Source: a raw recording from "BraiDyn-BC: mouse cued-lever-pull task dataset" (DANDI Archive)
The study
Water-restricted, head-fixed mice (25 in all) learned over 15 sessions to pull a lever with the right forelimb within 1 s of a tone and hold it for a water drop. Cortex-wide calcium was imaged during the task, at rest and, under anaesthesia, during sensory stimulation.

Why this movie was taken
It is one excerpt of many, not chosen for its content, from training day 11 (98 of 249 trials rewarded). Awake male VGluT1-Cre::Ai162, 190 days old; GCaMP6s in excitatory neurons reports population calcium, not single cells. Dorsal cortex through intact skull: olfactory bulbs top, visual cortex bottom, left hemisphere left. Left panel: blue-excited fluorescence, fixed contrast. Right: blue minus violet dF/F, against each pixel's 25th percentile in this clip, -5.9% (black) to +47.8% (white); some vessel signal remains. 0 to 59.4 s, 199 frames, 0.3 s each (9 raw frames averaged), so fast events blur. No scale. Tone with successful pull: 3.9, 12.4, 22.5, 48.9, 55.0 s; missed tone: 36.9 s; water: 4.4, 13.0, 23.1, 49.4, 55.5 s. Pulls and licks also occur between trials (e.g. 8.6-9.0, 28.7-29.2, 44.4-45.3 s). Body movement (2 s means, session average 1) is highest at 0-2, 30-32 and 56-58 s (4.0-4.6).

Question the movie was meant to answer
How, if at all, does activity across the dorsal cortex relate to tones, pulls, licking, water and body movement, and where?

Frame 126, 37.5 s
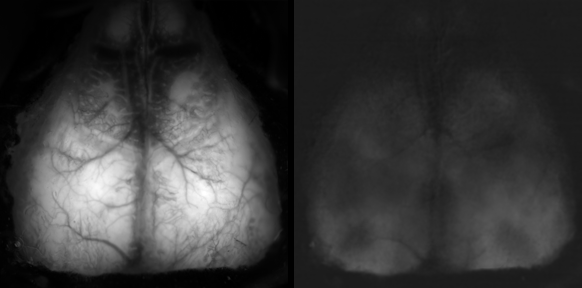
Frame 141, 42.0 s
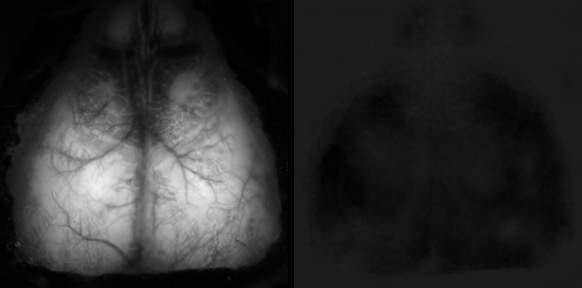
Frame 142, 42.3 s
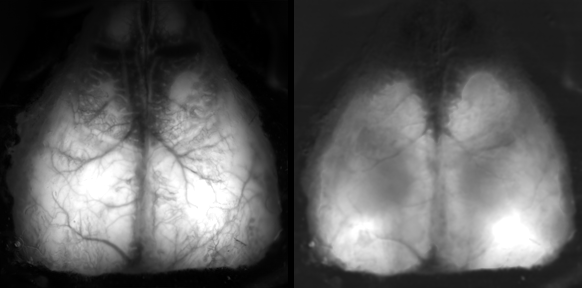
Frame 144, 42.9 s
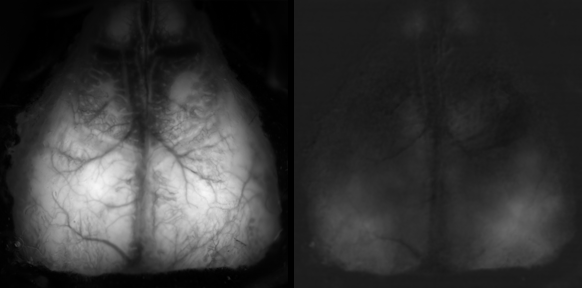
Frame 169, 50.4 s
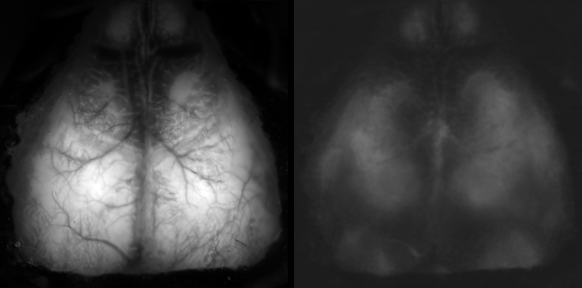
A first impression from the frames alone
A series of uncued pulls continues while the cortical pattern switches from volley to sensorimotor activity. Seen plus event list: pulls at 38.7, 40.3 and 42.2 s each come with a cortex-wide volley. The next, at 44.4 s, follows about 2 s later, close to the existing spacing, yet it brings bilateral lateral frontal and limb/trunk activity with low medial frontal and visual cortex. The fourth pull is longer and accompanied by licking; the earlier ones are brief and without licks. So lever movement alone does not predict the cortical state. Inference: brief pulls may be twitch-like outputs of a volley, or share its trigger, while the longer pull with licks is a goal-directed action run by a different network. The change could also end the volley state, since no further full volley is seen up to 59.4 s.

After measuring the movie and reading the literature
Some brief lever pulls coincide with cortex-wide flashes
In one mouse, 7 of 17 lever pulls in a one-minute clip, all lasting 0.4 s or less, came with a sudden whole-cortex flash, while the other 10 did not and mostly lit limb and lateral frontal cortex; why the two differ is untested, and three other mice did not show the pairing.

Tests that would establish the first reader's inference cannot be run here: there is no forepaw video, EMG, lever force, or 30 Hz imaging, so "twitch" and "goal-directed" remain untested. A test that I could run went against my own first explanation, a quiet prior state: movement in the bin before the pull does not differ between pull types (P 0.81).

The observation itself holds. Three short pulls at 38.7-42.2 s coincide with whole-cortex flashes of 19-28% mean dF/F, strongest in visual and medial frontal cortex. The 44.4-45.3 s pull shows the rewarded-pull map instead (r 0.94), with weak medial frontal and visual activity. Limb cortex is as active in absolute terms in the flashes; it only looks dark beside its neighbours.

Over the clip, 7 of 17 pulls have a flash, against about 2 expected from shifting, from redrawing within the same 2 s, or from matching movement level. Seven of 11 large flashes have a pull; four do not. The flash pulls last 0.4 s or less, but two other pulls this short lack a flash. Licks do not decide: 8.6 and 32.7 s have licks and flashes. Body movement in the same bin differs, but a longer pull may itself cause that. Nor is 44 s a unique switch, since sensorimotor pulls at 12.6, 22.8 and 28.7 s lie between earlier flashes.

Repetition is narrow. The same mouse at rest pairs 3 of 13 pulls with sharp flashes (P 0.07 within bins). Three other mice give 0 of 38 pulls, although two of them show flashes. The claim therefore covers one mouse.

Processing is an unlikely source. Flashes appear in the blue-excited panel (+10 to +18% display units) as well as after violet subtraction, with area-shaped maps. Averaging nine frames blurs duration and hides which event leads (fitted onsets within about 0.1 s either side); display clipping affects peaks and troughs; a one-minute excerpt could overstate the pairing.

The nearest paper opened, PMC5604087, describes similar brief, large flashes in GCaMP6 mice, mainly antero-lateral and without obvious behaviour. The dataset authors say their mice lacked these, and the posterior maximum differs, but without field potentials I cannot exclude them. Arousal twitches (PMC13326863) are another route. What remains new is the pairing of some short pulls with flashes in this mouse. All sessions of this mouse, with forepaw video and full frame rate, would decide.

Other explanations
1. Aberrant interictal-like discharge with a jerk (about 20%). For: prominence 19-32%, brief, bilateral, about 0.2 Hz, >=1.5 s apart; PMC5604087 describes >10% dF/F, brief, 0.1-0.5 Hz events. Against: strongest in visual cortex here, antero-lateral and uncommon in visual cortex there, without obvious behavioural signs; the dataset authors report no such activity. Untested: needs LFP. 
2. Pull duration, force or licking sets the map (about 20%). For: duration and lick associations. Against: licks with flashes at 8.6 and 32.7 s; brief lick-free pull at 24.3 s with the sensorimotor map; flashes without pulls; brief pulls in other mice without sharp flashes. Force not available. 
3. Coincidence within one clip (about 8%). Against: three nulls; but one minute, one mouse, post hoc. 
4. Motion or haemodynamic artefact (about 2%). Against: area-shaped maps, also in the blue channel, also without pulls. 
5. A single change ending the volley state at 44 s: rejected as stated. Sensorimotor pulls at 12.6, 22.8, 28.7 s lie between earlier flashes. No full flash follows 42.3 s, but 57.3 s is a broad 12.8% event, r 0.47, so a late lull is true and its meaning unknown.

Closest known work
Nearest: PMC5604087 (opened, passages): brief, large, bilateral cortical flashes in GCaMP6 lines; same amplitude and spacing, but mainly antero-lateral and with no obvious behaviour. Left as new: the pairing with short lever pulls, in one mouse. PMC13326863 (opened, passages): spontaneous whisks come with whole-body twitches and pupil dilation, and sounds evoke similar ones; auditory cortex, no lever or dorsal-cortex map. PMC5147796 (opened, passages): in rats involuntary movements correlate with cortical and striatal bursts, after striatal disinhibition. PMC9671502 (opened, passages): wide-field imaging of self-initiated pulls; no such split in the passages read. PMC12307678 (opened in part): pull-aligned maps. PMC10238096 (abstract only): cortex-wide neuromodulatory state signal.

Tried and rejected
Prior quiet state as the deciding variable: preceding movement bin does not differ (P 0.81). In the same mouse at rest even own-bin movement does not separate pulls (P 0.34). Lick as the deciding variable: fails at 8.6, 32.7, 24.3 s. One switch at 44 s: earlier alternation. Which comes first: unresolved. Tone as trigger: the missed tones at 36.9 s here and 12.2 s in mouse GC#66 coincide with flashes, but the five tones followed by successful pulls here evoke none; n = 2, only a lead. Anaesthetised movie: slow waves only (half-width 0.86-2.55 s).

